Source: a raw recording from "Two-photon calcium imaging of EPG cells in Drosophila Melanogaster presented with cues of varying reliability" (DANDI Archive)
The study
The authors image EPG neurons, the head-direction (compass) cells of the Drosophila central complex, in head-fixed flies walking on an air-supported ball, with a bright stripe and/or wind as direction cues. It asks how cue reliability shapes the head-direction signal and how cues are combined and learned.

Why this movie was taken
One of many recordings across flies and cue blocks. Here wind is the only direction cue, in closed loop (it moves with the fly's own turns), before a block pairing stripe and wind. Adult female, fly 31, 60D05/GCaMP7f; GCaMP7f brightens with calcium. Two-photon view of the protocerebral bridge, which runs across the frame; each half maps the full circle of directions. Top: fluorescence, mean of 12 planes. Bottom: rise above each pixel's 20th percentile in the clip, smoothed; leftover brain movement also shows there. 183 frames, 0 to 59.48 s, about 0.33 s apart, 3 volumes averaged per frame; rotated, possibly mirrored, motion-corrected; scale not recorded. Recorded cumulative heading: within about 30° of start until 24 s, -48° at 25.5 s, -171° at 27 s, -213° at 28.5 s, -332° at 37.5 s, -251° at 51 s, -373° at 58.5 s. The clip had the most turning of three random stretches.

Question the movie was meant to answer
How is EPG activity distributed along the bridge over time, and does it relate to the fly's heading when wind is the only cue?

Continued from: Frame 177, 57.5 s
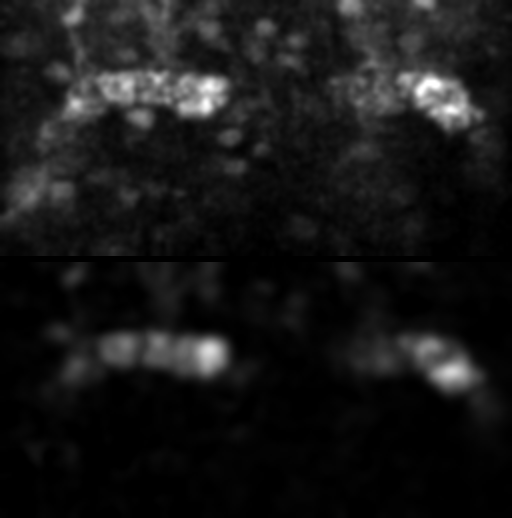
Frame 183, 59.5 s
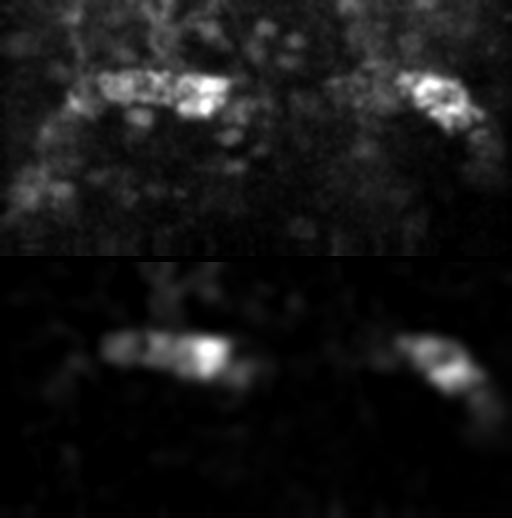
The EPG bump advances a little further, then rocks partly back, ending the clip near its original direction. From 57.5 to 58.8 s the first half's sixth glomerulus brightens and its medial neighbour switches on, while the third falls to background and then the fourth almost does. In the other half, the medial side fades as the two glomeruli beyond the current peak light up. By 59.5 s the fourth has partly recovered and the new medial and lateral activity has weakened.

The shift probably reflects PEN-driven recruitment with inhibition and calcium decay clearing the trailing side, and the return resembles the early rocking. Heading goes from -327° at 57 s to -373° at 58.5 s while the bump moves nearly 40°, so its return to the starting glomeruli after one full turn supports tracking. Overall, wind alone accompanied one broad, mobile bump that followed small turns closely, fell about one glomerulus or more behind during the fastest turn, and was back in register by about 54 s. Because self-motion could also produce tracking, the clip cannot show how much wind anchored it.

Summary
EPG neurons hold heading as one bump of activity on a ring, copied into each half of the bridge. From other work, local excitation and broad inhibition sustain the bump, PEN neurons push it during turns (PMC5440168), and ring neurons can anchor it to cues such as wind (PMC9477501). From 0 to 23 s, the bump rocked around one direction, mostly in step with small turns, as at 10.8–11.8 and 19.0–20.9 s. From 23.5 s it moved with a large turn and wrapped around the map's ends by 26.8 s, but fell about one glomerulus or more behind the heading. It advanced unevenly from 31.4 s, then followed small turns back and forth from about 37 to 51.6 s while this lag first held and then shrank. It moved forward, caught up by about 54 s and reached its original glomeruli by 57.5 s. Both copies shifted together throughout, so these were movements of one bump. It was about three glomeruli wide at half height and only slightly wider while moving.

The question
Largely yes. EPG activity forms one broad bump per half, and its position follows heading with wind as the only cue. It followed turns of 10 to 40° before the large turn (correlation about 0.7 over 17 heading samples) and even better from 33 to 48 s (about 0.9 over 11), and it returned to its starting glomeruli after one full turn. Tracking was imperfect: during the fastest turn, 123° in 1.5 s, the bump moved only about half to three quarters as far, and the resulting lag lasted over 20 s. A few swings, such as that at 17.3–18.0 s, have no matching sampled turn. Headings come every 1.5 s, from one clip of one fly. Wind moves with the fly's turns, so this movie cannot separate wind anchoring from self-motion.

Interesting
1. The bump under-rotated during the fast turn and was later corrected. It stayed roughly 25 to 80° behind, depending on how the glomeruli are weighted, then closed this gap between about 47 and 54 s, while still following small turns. PEN-driven bump speed saturates in a model of this circuit (PMC5440168), which could open the gap; wind could close it. Moderate confidence in the lag, low in the cause. Fit offset against full heading, then shift or remove the wind.

2. The bump's small swings are mostly signal, not noise. The excursion at 19.0–20.9 s returned by about 40°, as the fly turned back 39°. High confidence that they relate to turning, low that wind is needed. Correlate with full-rate turning velocity, and compare wind off and stripe blocks.

3. Probable cell bodies near the first half's third glomerulus and the other half's fourth rose about a second after these glomeruli and stayed high while the bump was there. Somatic calcium may be slower, or they may belong to neighbouring glomeruli recruited slightly later. Moderate confidence in the link, low in its meaning. Label single EPG neurons and compare soma and bridge kinetics.

